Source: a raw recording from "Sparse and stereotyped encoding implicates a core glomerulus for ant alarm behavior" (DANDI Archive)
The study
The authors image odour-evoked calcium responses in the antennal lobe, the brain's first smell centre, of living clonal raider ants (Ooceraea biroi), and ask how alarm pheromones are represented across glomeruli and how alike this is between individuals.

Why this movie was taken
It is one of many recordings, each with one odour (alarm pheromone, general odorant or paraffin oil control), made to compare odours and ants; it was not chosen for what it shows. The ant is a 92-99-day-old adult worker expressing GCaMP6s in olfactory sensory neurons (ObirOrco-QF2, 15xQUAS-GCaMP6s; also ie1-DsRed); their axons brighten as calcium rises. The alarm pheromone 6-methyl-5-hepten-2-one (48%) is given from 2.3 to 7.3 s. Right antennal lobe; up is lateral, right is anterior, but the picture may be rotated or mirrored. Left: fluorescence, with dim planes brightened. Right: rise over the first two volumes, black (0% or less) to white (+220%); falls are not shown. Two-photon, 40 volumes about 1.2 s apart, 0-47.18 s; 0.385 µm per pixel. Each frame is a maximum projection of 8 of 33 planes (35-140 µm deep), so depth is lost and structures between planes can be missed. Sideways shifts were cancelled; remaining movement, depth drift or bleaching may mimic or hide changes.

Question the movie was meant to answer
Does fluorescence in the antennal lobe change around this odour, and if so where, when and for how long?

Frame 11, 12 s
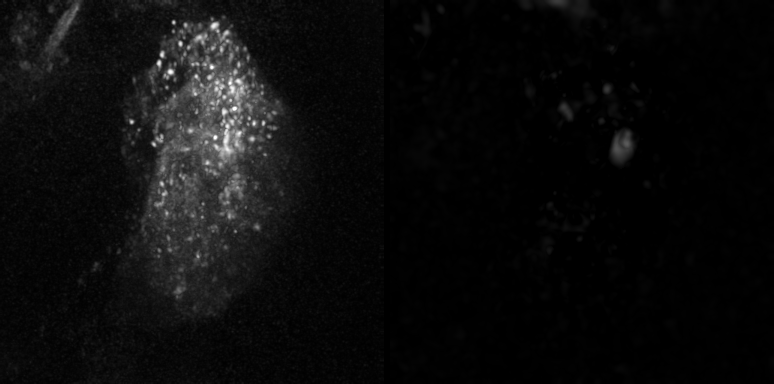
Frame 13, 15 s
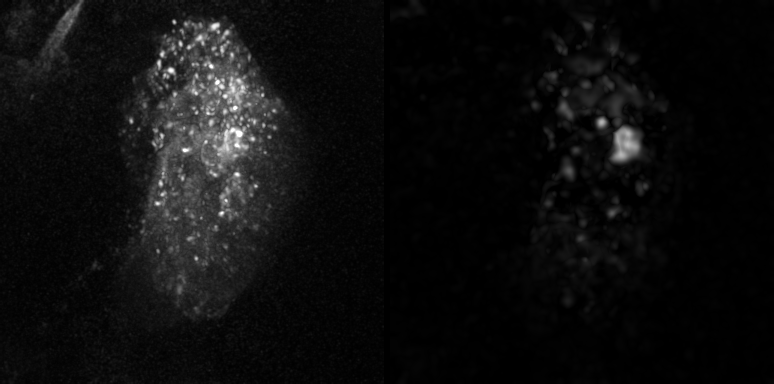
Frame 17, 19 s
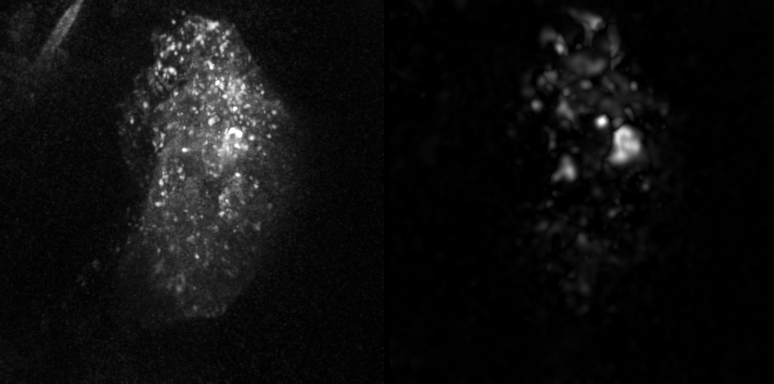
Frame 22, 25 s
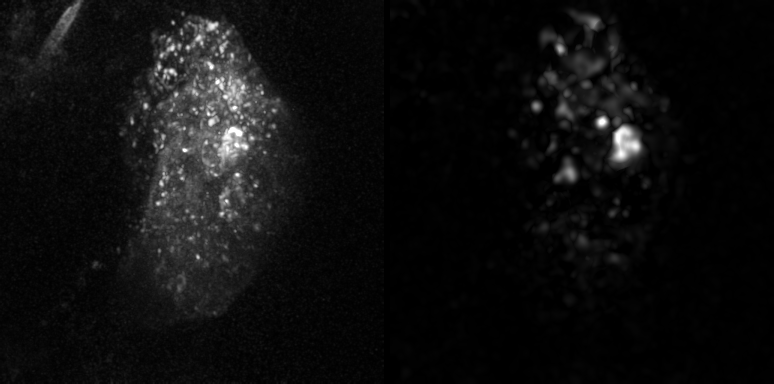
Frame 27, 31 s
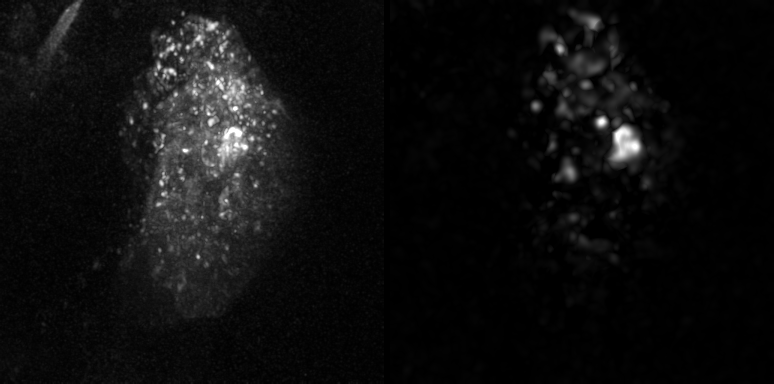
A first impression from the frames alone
One glomerulus responds after the odour pulse ends and has not recovered about 40 s later. Frames: sensory terminals first show a faint rise at about 8 s, after delivery ended at 7.3 s. They form a smooth oval by 12 s and climb slowly to about 33 s. They remain clearly raised at 39 and 47 s, when most displacement-linked signal collapses. Established: GCaMP6s normally decays within seconds once calcium falls, so sensor kinetics alone should not give this plateau. Inference: odorant retained on the antenna or tubing, prolonged firing of one receptor class, or slow calcium clearance in these terminals. A long-lasting input could suit an alarm signal, but this is speculative. The notes report that isopropanol in the same ant evokes an earlier rise that fades, which argues against a general delivery or clearance fault.

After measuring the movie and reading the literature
One ant smell unit stays on after odour
After a 5-second puff of one ant alarm chemical, one small unit of the ant's first smell centre brightened slowly in all four recordings from three ants and was still bright about 40 seconds later, but the actual odour at the antenna was not measured, so lingering odour may explain it.

First, what is missing. No measurement of odour at the antenna, no paraffin oil movie and no depth-registered stack was available, so cause cannot be settled.

In the main movie one glomerulus-sized patch of sensory axon terminals brightens slowly after a 5 s pulse of an alarm ketone and is still bright at 47 s. The lobe moves in depth, and the patch's time course correlates with that movement. In frames whose tissue still resembles baseline, however, it is at 0% at 7.3 s, 49% at 12.1 s, 146% at 38.7 s and 119% at 47.2 s, against 20-30% for the largest equal area elsewhere at those last three times. Raw brightness relative to its surroundings about doubles. The projection could have shaped small early values and plateau height, but hardly this.

The slow lasting rise is present in 4 of 4 recordings of the odour, from 3 of 3 ants. Persistence at matched depth is shown in 3 of 4; in ant C no late frame matches. It is absent with isopropanol in the same ant at the aligned site, and no area of that movie exceeds 15% over the last five frames.

The first reader's phrase 'after the pulse ends' should be weakened. The times are valve times. A later paper from the laboratory takes frames 1-5 as baseline, before responses are typically detected, and isopropanol itself first acts at 3.6-4.8 s. Lateness against neighbours is clear in one recording, where foci independent of movement are earlier and fade to 0.02-0.31 of peak while the patch keeps 0.69. But in that same recording the patch already reads 14-17% from 4.8 s, perhaps from movement. Across all foci it is later than only 7 of 22, 10 of 17, 5 of 7 and 5 of 46, a ranking dominated by foci that follow movement. In ant C another focus rises alongside and lasts.

Glomerulus-specific slow input, perhaps with lingering odour, is my preferred reading at about 50%; lingering odour alone is close behind at 38%. Both remain inference, as do glomerular identity and firing. Prolonged responses in insect receptor axons are known, and slower decline in one glomerulus of this ant is reported for another ketone. The source paper could not be opened and may well plot this site. What is left is a reproducible, long response to this ketone; an odour trace at the antenna with spike recordings would decide what it means.

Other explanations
1. Lingering or slowly arriving odour alone: about 38%. For: no odour trace; 48% source; valve times are not arrival times; isopropanol acts from 3.6-4.8 s and the first foci with this ketone at about 4.8-6 s; in ant C a second focus rises with the core and also lasts (end/peak 0.46); another site lasts with a second alarm ketone. Against: in the ant A repeat three foci decay while the core stays high. A high-affinity receptor could follow a weak tail and adapting neighbours would fade, but it should start early.
2. Slow calcium clearance or indicator behaviour: about 8%. Explains slow fall, not late rise.
3. Early suppression then release: within slow input, about 4%. Core/ring ratio dips to 0.92 at about 4 s in main and ant B and 0.93 in the repeat, not in ant C; overlaps displacement in the main movie.
4. Axial movement or bleaching as the whole effect: about 3%. Matched frames in 3 of 4 recordings and raw brightness go against it; it does inflate or deform the plateau and makes most widespread speckle.
Projection and excerpting: a maximum of positive dF/F over 8 planes biases upward, hides falls and can merge structures, and two baseline volumes are noisy. It could have produced the small early values and many foci, and could shift apparent shape; it is unlikely to produce the roughly twofold rise in the left panel, which is not dF-based but is also a projection. The record stops at 47 s, so recovery is unseen.

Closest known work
Nearest opened: PMC11265976. Same ant, indicator and imaging; 3-hexanone responses in PGb decline more slowly in old ants. Differs: other odour, no stated rise lasting 40 s, and this ketone is not in its described panel.
PMC5960692 (opened): fly receptor axons have 'on', 'off' and 'prolonged' calcium responses, with pulse shape measured by photoionisation detector. Same: glomerulus- and odour-specific outlasting. Differs: in most glomeruli baseline is reached within 20 s.
PMC9941220 and PMC13733831 (opened, no match for the search words). PMC2841603, carpenter ant glomerular imaging (not opened).
Left as new, relative to opened papers only: this ketone in this ant, with a reproducible site still bright about 40 s after a 5 s pulse. Recalled but not found: super-sustained fly and ultra-prolonged mosquito receptor neuron responses.

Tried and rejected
Displacement as sole cause: rejected by matched frames, except for late frames in ant C. Bleaching, saturation (15% of core pixels at most), repeated frames: rejected.
Core as always the strongest area: rejected; elsewhere reaches 102% v 30% (repeat, 9.7 s), and 56% v 42% and 81% v 29% (ant C, 9.7 and 12.1 s).
Lateness by ranking of foci: inconclusive. One small ant C focus, (210,208), peak 59%, is later than the core, at 35 s.
Ant B focus (207,221) drops abruptly when the lobe moves and was not used as a decaying neighbour.
Isopropanol comparison: my first alignment script failed; rerun, fields align at r 0.88-0.97, and the method recovered the repeat's known core offset (-4,-15) to within 5 px. The aligned site shows 8-26% up to about 16 s and near 0-3% at the end, and no area in the movie exceeds 15% over the last five frames. Depth match is still unverified.
4-methyl-3-heptanone site as the same glomerulus: not established.

